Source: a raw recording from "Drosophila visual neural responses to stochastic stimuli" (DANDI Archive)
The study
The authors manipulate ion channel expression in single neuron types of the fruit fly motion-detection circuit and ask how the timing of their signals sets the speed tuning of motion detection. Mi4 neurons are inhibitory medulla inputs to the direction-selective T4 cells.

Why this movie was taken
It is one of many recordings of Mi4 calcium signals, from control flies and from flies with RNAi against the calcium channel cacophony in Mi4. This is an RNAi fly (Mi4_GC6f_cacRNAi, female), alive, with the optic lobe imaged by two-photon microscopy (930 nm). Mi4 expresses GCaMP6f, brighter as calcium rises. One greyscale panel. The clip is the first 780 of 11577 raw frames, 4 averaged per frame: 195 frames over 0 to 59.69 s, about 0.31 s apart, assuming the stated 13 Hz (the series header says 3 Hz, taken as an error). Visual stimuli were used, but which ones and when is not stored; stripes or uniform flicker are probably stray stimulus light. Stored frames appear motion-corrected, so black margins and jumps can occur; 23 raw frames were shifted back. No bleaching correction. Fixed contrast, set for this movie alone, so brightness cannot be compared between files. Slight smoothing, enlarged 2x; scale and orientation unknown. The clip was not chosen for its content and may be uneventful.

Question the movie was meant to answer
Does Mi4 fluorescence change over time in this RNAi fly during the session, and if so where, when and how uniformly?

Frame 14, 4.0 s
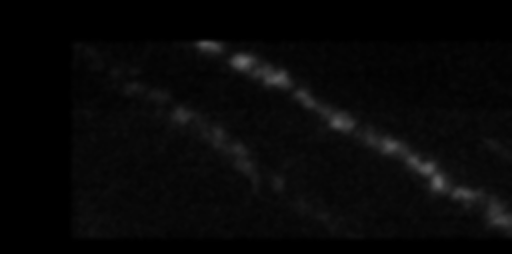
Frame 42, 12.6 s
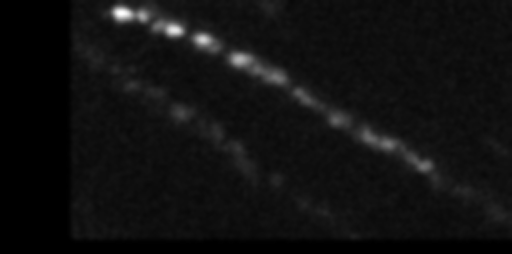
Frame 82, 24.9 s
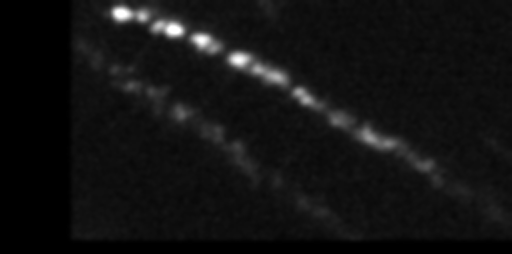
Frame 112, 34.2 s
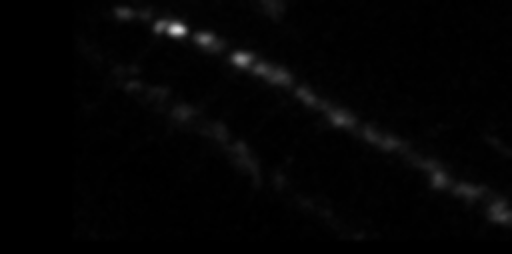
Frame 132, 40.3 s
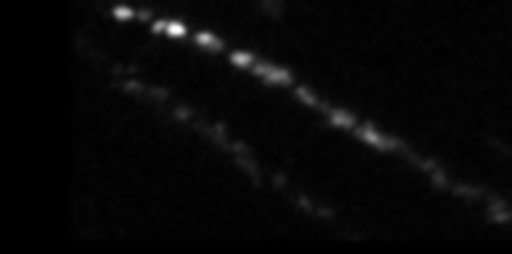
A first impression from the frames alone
Outermost Mi4 columns lose calcium when the rest of the array gains it, in both stimulus epochs. Frames show the compact far-end arbors becoming weak and diffuse in every haze pulse and reappearing between pulses (for example 10.2 against 11.7 s, 22.2 against 23.7 s). They also dim near 40.9 and 54.2-54.5 s, when haze is nearly absent, so stray light cannot produce the opposition. The band sits slightly differently in the field in pulses than near 40.9 s, yet the far end dims both times, which argues against one repeated tilt. Other work describes Mi4 as an ON cell with an inhibitory surround. A surround-dominated, off-screen receptive field is therefore the conservative explanation (inference); sign-inverted columns would be unusual.

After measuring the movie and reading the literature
Edge-of-array neurons dim while neighbours light up
In one living fly, two neighbouring clusters of Mi4 branches at one end of the imaged row lost roughly a third to a half of their calcium glow in all nine episodes when the rest of the row lit up, most simply because they sense only the inhibitory margin of the stimulus, something already described in other fly visual neurons.

What cannot be tested comes first: these files hold no stimulus record, receptive-field map, structural channel, second depth, or control fly with the same flashes. The dimming below is seen; its cause is inferred.

Mi4 is a columnar medulla neuron whose voltage rises with luminance (PMC8891015). In this one cacophony-RNAi fly, the measured segments along most of the row brighten about two- to seven-fold during seven roughly 2 s haze pulses. Two arbor clusters at the lower-right end (x466 and x499) do the reverse, in 7 of 7 pulses and in 2 of 2 later events when haze is nearly absent and raw values fall too. A third cluster, x439, is mixed. The drop is to about 0.52-0.63 of the dark level over pulses and about half in the late events.

Could processing have made it? Haze subtraction cannot explain the raw late-event fall. Haze is even to the last pixel column (0.98-1.02), so shifted raw frames with black margins did not dilute this edge, and wide strips agree with narrow ones. Averaging four raw frames blurs time to 0.3 s but cannot reverse sign. Focus is less certain: a static strand nearby also falls, by about 9% on average, and late-epoch brightness correlates with sideways shift (r = -0.57), yet movement in the dark does not dim the end (76 against 70). A small optical share is possible; a halving from it is unlikely.

The best reading is inhibition from the receptive-field surround in columns whose centres the stimulus missed. It accounts for the sharp sign change, the mixed border arbor, and the sustained suppression that outlasts the light by seconds. In one late event the border segments dip (0.76-0.85) and then rise, and the end is suppressed before its nearer neighbours fire; in the other event there is no such dip, so this support is weak. Other facts do not fit a simple opposition: in frames 2-13 both ends are bright, and suppression weakens across the pulses. No ON centre response was ever seen at the end, so truly light-suppressed columns remain possible.

None of 5 other Mi4 movies shows such an edge, but none has the flashes, so neither generality nor RNAi dependence is tested.

The effect is known in kind: PMC8967382 reports and discards opposite-polarity ROIs with off-screen receptive fields, and PMC8371135 says the same of a few Tm9 cells. What remains is an instance in Mi4. The source paper could not be read.

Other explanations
1) Tilt, depth change or movement, about 0.06. For: |dx| correlation -0.57 in the late epoch, residual 2 px, strand down about 9%. Against: 9 of 9 episodes halve or nearly so while the strand changes at most 17%; motion in darkness without light does not dim the far end (76, n=6, vs 70 still, n=23). No structural channel, so not excluded.
2) Haze subtraction, averaging or motion-correction margins, about 0.01. Against: raw late-epoch values halve; haze at the margin is 0.98-1.02; wide strips agree.
3) Truly light-suppressed end columns, or another labelled cell type, about 0.10. For: no ON centre response in 2 of 2 clusters. Against: mixed sign at the border; 0 of 5 other flies show an inverted edge, though with other stimuli.
4) Altered inhibition caused by the RNAi as the sole cause, about 0.05. Not testable here; inverted responses are reported for other cell types elsewhere.

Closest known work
Nearest: PMC8967382 (opened). Its Methods say that in some recordings a minority of ROIs respond with opposite polarity, that their receptive fields lie outside the stimulation screen (citing Fisher 2015, Freifeld 2013), and that they were discarded. Same: polarity inversion in a minority of ROIs. Differs: lamina neurons L1-L3, no RNAi. Left as new: only an instance in Mi4, with its spatial boundary and time course.
PMC8371135 (opened): Fig. 7f caption says a few Tm9 cells decrease calcium to full-field OFF, likely because receptive fields are outside the screen; the caption suggests the plot shows it.
PMC8891015 (opened): Mi4 voltage correlates positively with luminance; neurons near the screen bezel were excluded to cover the surround. Off-screen inversion not reported in passages read.
PMC13211874 (opened): proposes C2 as a source of centre-surround inhibition in lamina and medulla neurons; Mi4 not imaged in passages read.
PMC6845231 (opened) and PMC6823504 (opened): nothing on off-screen inversion in passages read. Fisher 2015, Freifeld 2013, Arenz 2017: not opened, known here only through citations.

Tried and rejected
Haze subtraction as cause (raw late-epoch fall); strip width and ROI slippage; black-margin dilution at the right edge; motion or focus (static strand, dark moving frames; not fully excluded); saturation (the far end is far below full scale); bleaching (recovers between pulses and after the last, checks, though a slow drift exists). A surround-then-centre sequence was tested in both late events and seen in only 1 of 2. Lower-layer terminals of the end columns lie outside the field and could not be tested. A comparable edge was sought in 5 other movies and not found.

